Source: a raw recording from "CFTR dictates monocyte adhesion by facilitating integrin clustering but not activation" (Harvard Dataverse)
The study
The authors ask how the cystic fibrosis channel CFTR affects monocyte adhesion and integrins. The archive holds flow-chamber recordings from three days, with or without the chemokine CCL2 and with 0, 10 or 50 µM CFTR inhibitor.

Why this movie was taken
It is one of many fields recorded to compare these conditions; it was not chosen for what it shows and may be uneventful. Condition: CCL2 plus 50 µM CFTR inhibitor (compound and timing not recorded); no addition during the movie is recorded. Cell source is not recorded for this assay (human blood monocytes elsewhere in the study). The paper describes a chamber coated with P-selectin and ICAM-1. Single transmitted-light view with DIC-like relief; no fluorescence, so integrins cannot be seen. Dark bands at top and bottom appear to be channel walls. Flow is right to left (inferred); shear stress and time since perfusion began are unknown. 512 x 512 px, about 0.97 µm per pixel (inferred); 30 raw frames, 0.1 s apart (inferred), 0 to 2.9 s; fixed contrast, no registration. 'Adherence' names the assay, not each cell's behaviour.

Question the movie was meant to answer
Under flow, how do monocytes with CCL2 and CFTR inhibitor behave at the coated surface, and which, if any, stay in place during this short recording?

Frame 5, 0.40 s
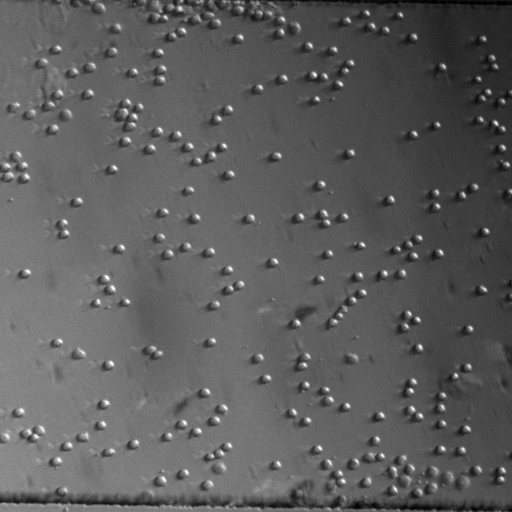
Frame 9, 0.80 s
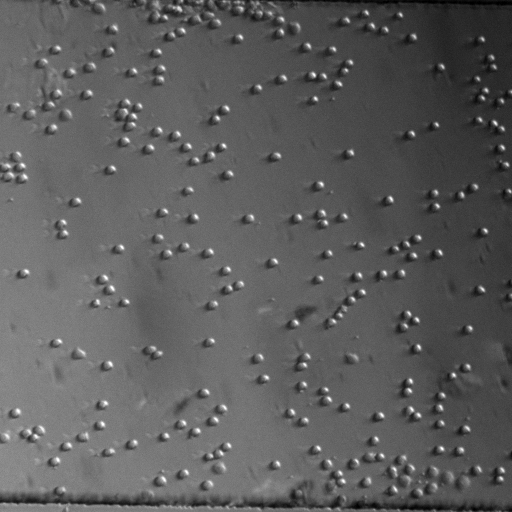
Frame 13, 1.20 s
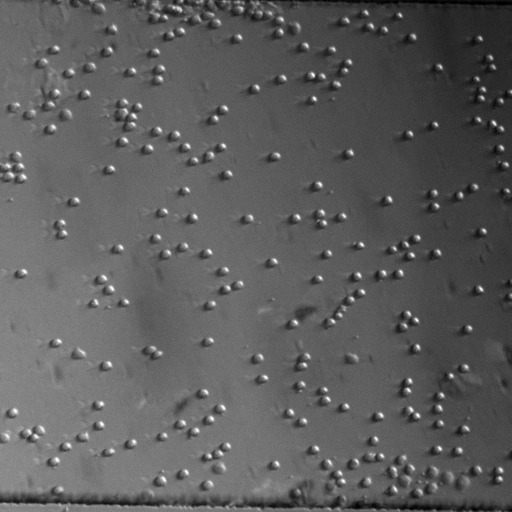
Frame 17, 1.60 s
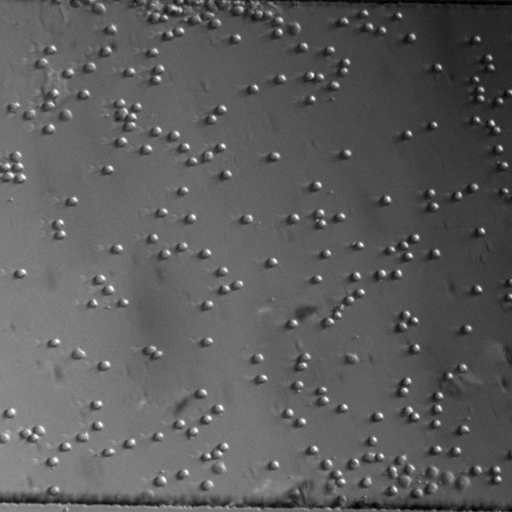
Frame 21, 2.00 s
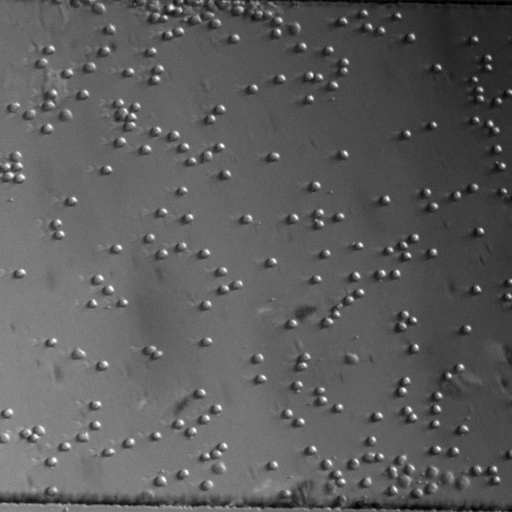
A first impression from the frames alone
Monocytes that slip are caught again within about one cell diameter. Frames and notes: separate slips of about 6-8 µm and one of about 12 µm each ended in slow motion again, and no clear escape into the stream was seen. Established: rolling leukocytes can be held by extended membrane tethers, whose length limits how far a cell swings after its other bonds fail. Inference: a pre-existing tether becoming taut, rather than a chance new P-selectin bond, could set the stopping distance. If so, the cells keep a reserve hold despite inhibitor. The few events and 0.1 s sampling cannot separate this from a high rate of rebinding.

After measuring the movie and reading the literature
Slipping monocytes are usually, not always, caught again
White blood cells creeping along a coated wall under flow sometimes jump by roughly half to two cell widths and then creep on: in six short recordings, 28 of the 32 larger releases whose outcome could be read ended this way and 4 ended with the cell tearing free, with or without the drug.

What cannot be settled comes first. Whether a membrane tether stops a slipping monocyte needs visible tethers or much faster sampling. This movie has neither, and the slip-length test that could be run found no preferred stopping distance.

The slips are real. Most cells creep leftward at about 3 µm/s. Three named cells jump 6.1, 6.5 and 11.6 µm between consecutive frames and then creep again; a fourth, inside the crowd, is less certain. Tracking noise is 0.08 px, and neighbours do not jump with them.

In this field, 5 of 5 larger slips followed long enough were caught again. Across six movies it was 28 of 28, but tracking favours cells that stay. Counting four escapes found separately, 28 of 32 readable releases were caught, and 9 of 12 under CCL2 with inhibitor. No escape here is therefore what a small sample would give. Six slips also exceeded one cell diameter, reaching 19 µm. The title's rule is a tendency.

Slips and recapture occur in all five other movies, treated or not. There is no consistent inhibitor pattern, though fields vary too much for a strong negative. Nothing here supports a special reserve hold despite inhibitor.

The likeliest cause is the known one: in labelled neutrophils on P-selectin, a tether breaks, the cell microjumps and remaining attachments keep it rolling. A freed cell would travel 6-12 µm in about 10-20 ms, so slipping cells were either still attached or rebound very fast. Isolated slips are more spread than an exponential above 1.5 µm, but not significantly so above 2 or 3 µm. Neither mechanism is excluded.

The largest slip here turns about a touching neighbour. I first thought contact might act as an anchor. Tests weaken this: contact is not significantly enriched (3/6 above 10 µm, 20/70 above 3 µm, baseline 23%), sideways motion is ordinary (p=0.77), and one touching cell escaped. Spacing was nearer constant than a straight path predicts in 14 of 19, which simple steric contact can explain.

Could processing have made this? The jumps and streaks are visible in raw or median-subtracted frames. Event counts depend on thresholds and 3 s excerpts, and scale and frame rate are inferred. Faint downstream blobs shift with field position and are read as optical ghosts.

The source paper could not be opened; its record does not mention slips. Overall: a real, ordinary behaviour, known in kind, with mechanism untested.

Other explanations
(1) Fast new P-selectin bonds, about 35%. For: near-exponential slips above 2 µm; escapes occur. Against: must stop a free cell within about 10-20 ms. Not separable here.
(2) Hold or guidance by a touching neighbour: not a general cause (about 10%); possible for a few. For: main's largest slip turned 65 to 133 degrees about its neighbour at 9.7-10.2 px in one frame, reaching 10.5 px by f25 where a straight path gives 12.1; in 14 of 19 touching slips spacing was nearer constant than a straight path predicts. Against: touching before the slip is not enriched (20/70 at >=3 µm, 11/32 at >=5, 3/6 at >10; baseline 23%, p=0.25, 0.14, 0.14); sideways shift does not differ from isolated slips (p=0.77); one other2 escape left a touching neighbour. Steric or wake effects suffice.
(3) Crowding or debris: possible for those two main slips.
(4) Stage jump or tracking error: not supported for the listed slips.
(5) Inhibitor effect: no consistent effect. Acceleration rates per moving-cell second 0.10, 0.44, 0.07 with inhibitor; 0.13, 0.09 vehicle; 0.37 CCL2 only. Fields vary more than conditions and no formal test was made.

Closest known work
Nearest opened: PMC4928115 (passages). Neutrophils on P-selectin at 10 dyn/cm2 with labelled tethers: a tether break gives a forward microjump, and several breaks within about 0.5 s a very large jump. Same: jump within continued rolling. Differs: mouse neutrophils, tethers seen (n=22 breaks); here monocytes, ICAM-1 as well, no label, larger jumps, shear unknown. Left as new: only the cell type, coating and a count of recapture versus escape.
PMC8230032 (passages): review; tether breaks give a transitory jump of about 2 µm and multiple tethers stabilise rolling, i.e. the proposed reserve hold.
PMC3656870 (passages): THP-1 monocytic cells form several tethers on VCAM-1 with MCP-1/CCL2; AFM, no flow.
Seen in search only: PMC2787012, PMC4474963.
Ramachandran 2004 and Schmidtke & Diamond 2000 could not be opened. Two searches surfaced nothing on pivoting about a touching cell, which is weak evidence of absence.

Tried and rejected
Neighbour hold as general cause: run after the first draft; no enrichment, no distinctive sideways motion. Fixed slip length: not found. Downstream blobs as slings: offset depends on field position (Spearman -0.77 main, -0.85 other2) and they occur beside still cells too, as an optical ghost would. Inhibitor dependence: no consistent pattern. Main track 364 was a ghost. The other7 f24 streak was a passing cell.

